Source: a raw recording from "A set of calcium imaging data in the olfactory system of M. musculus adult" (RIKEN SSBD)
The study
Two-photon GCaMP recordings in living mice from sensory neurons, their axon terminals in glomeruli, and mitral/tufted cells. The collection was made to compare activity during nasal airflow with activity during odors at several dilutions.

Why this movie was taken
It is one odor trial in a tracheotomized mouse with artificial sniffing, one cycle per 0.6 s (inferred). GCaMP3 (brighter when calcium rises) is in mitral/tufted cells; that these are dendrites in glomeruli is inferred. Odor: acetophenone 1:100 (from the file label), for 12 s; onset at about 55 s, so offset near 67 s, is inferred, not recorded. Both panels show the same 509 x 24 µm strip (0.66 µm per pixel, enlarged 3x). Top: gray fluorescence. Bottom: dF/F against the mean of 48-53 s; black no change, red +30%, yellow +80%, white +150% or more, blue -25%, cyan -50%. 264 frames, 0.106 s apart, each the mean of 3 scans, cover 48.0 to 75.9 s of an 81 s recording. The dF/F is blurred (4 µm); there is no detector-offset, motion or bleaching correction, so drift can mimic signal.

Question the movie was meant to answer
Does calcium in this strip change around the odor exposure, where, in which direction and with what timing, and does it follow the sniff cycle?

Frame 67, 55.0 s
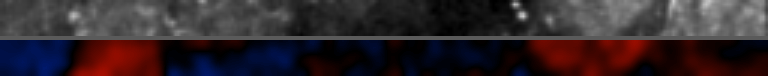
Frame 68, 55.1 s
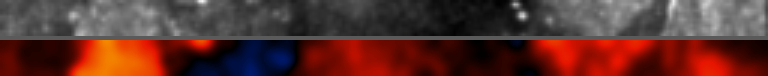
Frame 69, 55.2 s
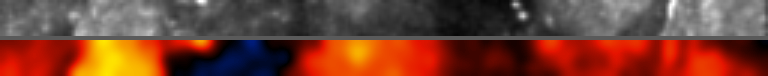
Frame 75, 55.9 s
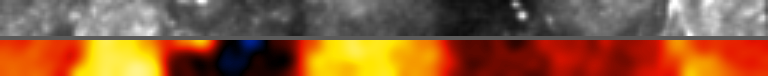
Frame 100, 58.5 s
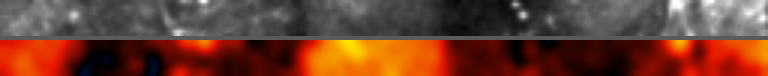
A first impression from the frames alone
Glomeruli that respond first lose their response, while later ones sustain it. Seen: at 55.0 s the 60 µm and 80 µm tufts are the clear leaders. Both lose most of their response by about 58.5 s. The dim-zone tuft and outer end ignite at 55.1-55.2 s, the farthest outer edge about 55.4 s and the 90 µm stretch over seconds, and these still pulse at 66 s. The inner farthest tuft is intermediate: it joins weakly early and fades slowly. Inference: early onset could mark high-sensitivity receptors that a 1:100 odor drives into strong adaptation or depolarization block, while less sensitive ones keep following each sniff. Latency and persistence would then share one cause. With about six patches the order could be chance.

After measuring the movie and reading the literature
Two earliest smell responders fade within seconds
In one strip of one mouse's smell center, the same two of eight measured regions reacted first to a strong 12-second smell and then lost their response within seconds in four of four repeats, while most of the others lasted; the cause was not tested, and among the other six regions starting later did not reliably mean lasting longer.

The decisive tests are missing: no lower dilution, other odor, other field or sensory-axon recording was available, so the cause is untested. The one general test that could be run, whether later onset predicts longer persistence beyond the two leaders, was not reliably passed.

The strip crosses about seven glomeruli of mitral/tufted cells (identity inferred) in one mouse with artificial sniffing, measured at 0.60 s per cycle. I measured eight regions in four trials of the same field.

The core of the observation holds. Two tufts, A (about 60 µm) and E (about 80 µm), are the first two of eight in 4 of 4 trials at all five thresholds tried, and the two least sustained in 4 of 4. They lead the dim-zone tuft by about 0.10 and 0.16 s, only 1-1.5 frames after three-scan averaging. Both lose half their response within 1.5 s, while the dim zone, outer end and 90 µm stretch keep 57-71% of peak and still pulse with each sniff.

The rule as worded does not hold. Without the leaders, rank correlations run from 0.09 to 0.89, and at 25% of peak from 0.09 to 0.37. The inner part of the 90 µm stretch starts early and persists best; the farthest edge starts with the dim zone yet keeps only about a third to two fifths. Four repeats add reliability, not cases: by chance the two earliest would be the two least sustained in 1 of 28 arrangements.

The leaders also do more than fade. A falls below baseline during the odor in 4 of 4 trials, E in 3 of 4. A stays 16-21% low until the recording excerpt ends, without its airflow rhythm. This cannot be credited to the leaders alone: the sustained outer end also undershoots by 8-14% after the odor, and rhythm weakens in other regions.

Strong receptor drive followed by adaptation or depolarization block is my best account, about even odds. E's almost tonic peak fits it; A's clear early sniff modulation and the lack of any link to response size do not. Inhibition, cell-type mix and chance remain open. Averaging, blur and color mapping could distort the small onset gaps and E's baseline, but not the repeated region-specific fading.

The ingredients are known: affinity-driven early recruitment, peripheral habituation and early adapting tufted versus later mitral cells, the nearest opened paper (PMC4219419). What may be new is only this pairing within one glomerular field. The likeliest prior reports and the probable source paper could not be opened. The deciding test is the same field at lower dilutions, with axon imaging.

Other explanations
1. Inhibition within or between glomeruli silences the leading tufts (about 20%). For: B dips, then rises as A falls (slow correlation -0.92 to -0.96); an inhibition model predicts drops in high-affinity glomeruli (PMC11908152). Against: A's deficit outlasts the odor by 9 s; B's half-rise lags A's half-decay by a variable 0.7-1.6 s. Long-lasting presynaptic inhibition is not excluded.
2. Tufted versus mitral dendrite mix (about 10%): tufted cells are early and adapting, mitral cells later and heterogeneous (PMC4219419). Against: a glomerulus holds both types, and this does not readily explain A's prolonged fall below baseline. Mix not visible here.
3. Chance pairing of two unrelated properties (about 15%). The two earliest of 8 being also the two least sustained has probability 1/28 if unrelated; repeats do not lower it, and the order is unreliable among the other six.
4. Artefact, under 5%. Drift, bleaching or saturation would not give region-specific, repeated fading. The movie averages 3 scans per frame (0.106 s), blurs 4 µm and maps dF/F to color. Onset gaps of 0.10-0.16 s are 1-1.5 frames and rely on interpolation, but the pair leads in 4 of 4 trials at all five thresholds. Small baseline shifts in E (-0.01 to -0.10) could be motion or bleaching; shifts reach about 2 µm in trials 12-14. Blur and scatter may mix neighbors (A and B1). The 24 µm strip samples only part of each glomerulus.

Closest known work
Nearest opened: PMC4219419 (Adam et al. 2014; passages). Tufted cells: fast onset, then adaptation over 15-s odors; mitral cells: later, stable, slow or rising. Same: early goes with adapting, late with sustained. Differs: cell types and somata, not glomeruli. Left as new: two leading tufts out of eight regions within one field fading in 4 of 4 trials, one falling below baseline.
Other papers (passages opened unless stated):
PMC4585128: 30-s odor habituates mitral/tufted glomerular signals, attributed to reduced peripheral input; summarizes Lecoq 2009. No latency relation seen.
PMC5684307: primacy code, high affinity means early. No fading.
PMC11908152: high-affinity glomeruli drop at high concentration through inhibition, stated not to be rapid adaptation.
PMC7198493: receptor neurons lacking OMP burst, then fall silent by depolarization; mutant.
PMC8474650: heterogeneous adaptation of mitral/tufted glomeruli.
PMC7073388: onset and decay of paired glomeruli, 2-s odors; no latency-persistence test seen.
PMC6597857: low-rate inhalation, designed to minimize adaptation.
PMC5890244, PMC9352350, PMC8092659, PMC6397951: acetophenone-sensitive receptors, receptor recovery or latency only.
Not open, likeliest prior reports: PMC6666444 (Lecoq 2009), PMC6674558 (Spors 2006).

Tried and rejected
Graded latency-persistence law: looked strong with a raw fixed threshold; unreliable without the two leaders. Per-column correlation: not independent, neighboring columns share a glomerulus. Persistence caused by pre-odor airflow rhythm: rejected, D persists with little (0.007-0.012) while A had more and faded. Response size: rejected. My own earlier argument that only the leaders stay depressed after the odor: withdrawn, O undershoots too. B's rise as release from A: undecided. Motion, bleaching, saturation: rejected for the fading. Ten searches found no paper testing onset rank against persistence across glomeruli.

